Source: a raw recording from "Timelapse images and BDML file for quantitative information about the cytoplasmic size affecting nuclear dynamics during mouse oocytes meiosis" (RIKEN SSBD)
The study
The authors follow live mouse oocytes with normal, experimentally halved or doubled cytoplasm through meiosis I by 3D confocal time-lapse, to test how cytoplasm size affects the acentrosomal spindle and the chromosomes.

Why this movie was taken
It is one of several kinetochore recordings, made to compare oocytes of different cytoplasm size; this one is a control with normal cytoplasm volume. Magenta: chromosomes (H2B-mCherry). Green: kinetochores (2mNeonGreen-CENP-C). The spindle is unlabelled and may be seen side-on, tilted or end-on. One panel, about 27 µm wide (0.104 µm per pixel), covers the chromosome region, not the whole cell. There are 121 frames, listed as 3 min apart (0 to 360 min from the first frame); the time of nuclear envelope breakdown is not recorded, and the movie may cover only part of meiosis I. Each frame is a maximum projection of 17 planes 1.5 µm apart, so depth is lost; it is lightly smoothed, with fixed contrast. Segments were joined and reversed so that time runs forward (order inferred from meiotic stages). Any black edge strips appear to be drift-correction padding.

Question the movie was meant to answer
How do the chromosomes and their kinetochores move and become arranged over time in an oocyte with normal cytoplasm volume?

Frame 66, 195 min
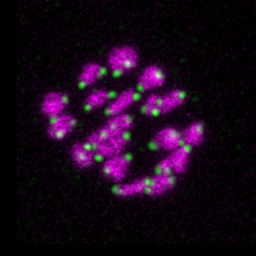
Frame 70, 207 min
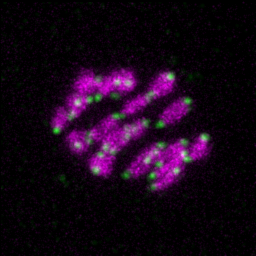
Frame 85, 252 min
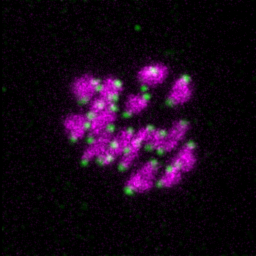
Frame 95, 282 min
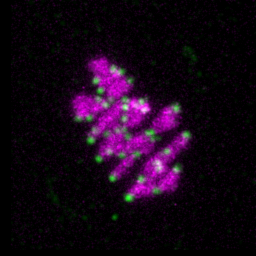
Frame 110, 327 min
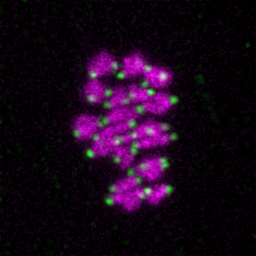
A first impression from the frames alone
Faint CENP-C-channel signal marks what look like the two spindle poles. The notes treat the spindle as invisible. From about 204 min, weak, irregular patches in the kinetochore channel lie away from all chromatin, roughly symmetrically about the belt and in line with the bivalent rods. They appear to follow the axis as it turns (207, 216, 225, 234, 267, 282 min). By eye they are roughly 19-21 µm apart, a plausible pole-to-pole distance in projection. They are barely above background, sometimes only one is clear, and I do not see them convincingly before about 200 min. If real, they could be tagged CENP-C or fragments collecting at acentrosomal microtubule-organising centres, or autofluorescent vesicles gathered at the poles. Either way they would give an internal marker of spindle axis, tilt and length in a recording with no spindle label. Their late appearance could report pole maturation or the poles entering the imaged depth.

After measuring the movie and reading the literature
Faint green patches mark likely spindle poles
In three of six live mouse eggs whose spindle was not labelled, the green kinetochore channel also shows two faint patches, one on each side of the chromosomes, that sit where the spindle poles should be and turn with the chromosomes; what they are made of is untested.

A mouse oocyte builds its first meiotic spindle without centrosomes, gathering many small microtubule-organising centres into two broad poles. These recordings label only chromosomes and kinetochores, so the poles should be invisible. The first reader noticed two faint green patches beyond the chromosomes and suggested they were the poles. No tubulin, organising-centre, uninjected or free-fluorophore control is available, so pole identity is inferred and composition untested.

The patches are real. Brightened frames show irregular blobs and arcs on either side of the belt. Over all 121 frames, detection that ignores the axis gives 54 opposed pairs, 49 of them within 25 degrees of an axis measured separately from kinetochores; shuffling the axes in time gives at most 74%. In the best stretch the patches turn with the chromosomes (r=0.88). Peaks lie 9-10 um out, clear of chromatin, with no magenta counterpart, at roughly 3-7% of kinetochore brightness.

They repeat, but not everywhere. Two oocytes with halved cytoplasm show them as clearly (30 of 32 and 48 of 50 pairs on axis). So 3 of 6 oocytes are clear. The second control has only 7 opposed pairs in 151 frames, although synthetic patches as faint as 5 grey levels were found in 62% of the frames tested there: it really lacks patches of this strength and has only a broad, weak axial excess. The electrofusion control is weak and the test insensitive; the short early movie shows none.

The late onset is not supported. A weaker, less secure axial excess appears at about 60-132 min, vanishes in the ring stage although the axis is well defined, and returns. The excess grows with projected kinetochore-pair length in four movies (r=0.45-0.67), not in the electrofusion control; tilt and bivalent stretching both lengthen pairs, so the cause stays open.

That the patches mark poles is likely (about 90%) in the three clear oocytes. Their substance is a toss-up between a small pool of tagged CENP-C (40%) and green vesicles or organelles (40%). The oocyte without them, and the poor match with label brightness, count against a regular CENP-C pool. Transport off kinetochores is unlikely, since CENP-A/B/C antigens stayed off poles in human cells.

The record mentions no such signal and its paper could not be found. The nearest result opened is CENP-V at mouse oocyte poles. What is new is an unexpected marker of spindle axis in some CENP-C recordings; a Cep192 co-label and an uninjected oocyte would show what it is.

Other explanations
1. Autofluorescent or label-containing vesicles or organelles gathered at poles, about 40%, now equal with my first choice. FOR: patchy, motile texture; oocyte-to-oocyte difference (absent at this strength in L19). AGAINST: no magenta counterpart; no equally strong patches elsewhere in L24, L9 or L2. Green-only autofluorescence is not excluded. 
2. Non-specific trapping of the tag or overexpressed protein at poles, about 15%; would look the same here. 
3. Dynein-driven transport of CENP-C from kinetochores to poles, about 3%. AGAINST: in HeLa cells anti-centromere antigens (CENP-A/B/C) did not move to poles under NDGA (PMC3030593). 
4. Kinetochore halo, compression or padding, <2% for the three clear oocytes, perhaps 25% for the weak excess in L19 and the electrofusion control: the looser-mask permutation test gave p=0.006 in L9 frames 1-20, where no patches are seen, so it is over-sensitive, and in the electrofusion control magenta is also raised on axis in frames 1-60 (1.08-1.22 against 0.86-0.94). 
5. Time course: tilt or stretch against late pole maturation. On-axis excess rises with projected kinetochore-pair length in L24, L9, L2 and L19 (r=0.45, 0.67, 0.62, 0.52) but not in the electrofusion control (-0.04). It does not follow axis coherence in L24, L9 or L2 (-0.04, -0.29, -0.19), and L24 frames 46-60 have a well-defined axis (R 0.61) but no patches. Projected length grows both with less tilt and with bivalent stretching, so cause is not separated.

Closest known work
Nearest opened: PMC8586017 (passages). CENP-V in mouse oocytes sits at centromere regions, MTOCs and spindle, enriched at spindle poles in metaphase I and II. Same: a centromere-named protein at oocyte poles. Differs: CENP-V is a microtubule-binding protein; CENP-C at poles is not reported in the passages read. 
Left as new: paired axial patches in a CENP-C recording of living mouse oocytes, in 3 of 6 oocytes, usable as an axis marker; not a proven CENP-C pool. 
PMC4501430 (opened, passages): MTOCs fragment then merge into two poles; matches form and place, using MTOC markers. 
PMC7253481 (opened, passages): same laboratory, injects tdTomato-CENP-C; no polar CENP-C mentioned in the passages read. 
PMC3030593 (opened, passages): checkpoint proteins travel to poles in HeLa cells, anti-centromere antigens do not. 
PMC10987117 (abstract only): RNF20 at centromeres and spindle poles of mouse oocytes. 
A direct search for a polar or centrosomal CENP-C pool returned nothing matching.

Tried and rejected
First axis-aligned map failed on an old numpy argument; redone. 
First mask let in kinetochore light near outlying chromosomes; stricter masks in checks. 
Windows in checks were chosen after viewing; a check repeats the pair test on all frames, with time-shuffled axes and synthetic patches. 
Detector sensitivity in L24 itself is only 37% and 63% for 5 and 10 grey levels, partly because its own patches compete with the synthetic ones, so missing frames are not evidence of absence. 
Label amount as the reason for weak L19 patches: dropped. 
Simple tilt as the whole explanation of the gap at frames 46-60: not supported. 
Spindle length with cytoplasm size: 17.8-17.9 um in two halved oocytes against 18.5 um in L24, within scatter (SD 1.4-1.8) and uncorrected for tilt; no conclusion. 
Could projection, averaging or excerpting produce it? Projection shortens distances, hides depth, and could add material from other depths, but not opposed patches that follow the axis in three oocytes. Averaging is not needed there, since single frames show the patches; it is needed in L19 and the electrofusion control. The black strips are masked out. Fixed contrast clips the background, so percentages are approximate. 
Frames are not independent; p values and shuffles treat them as units. The repeat across oocytes is the stronger evidence.

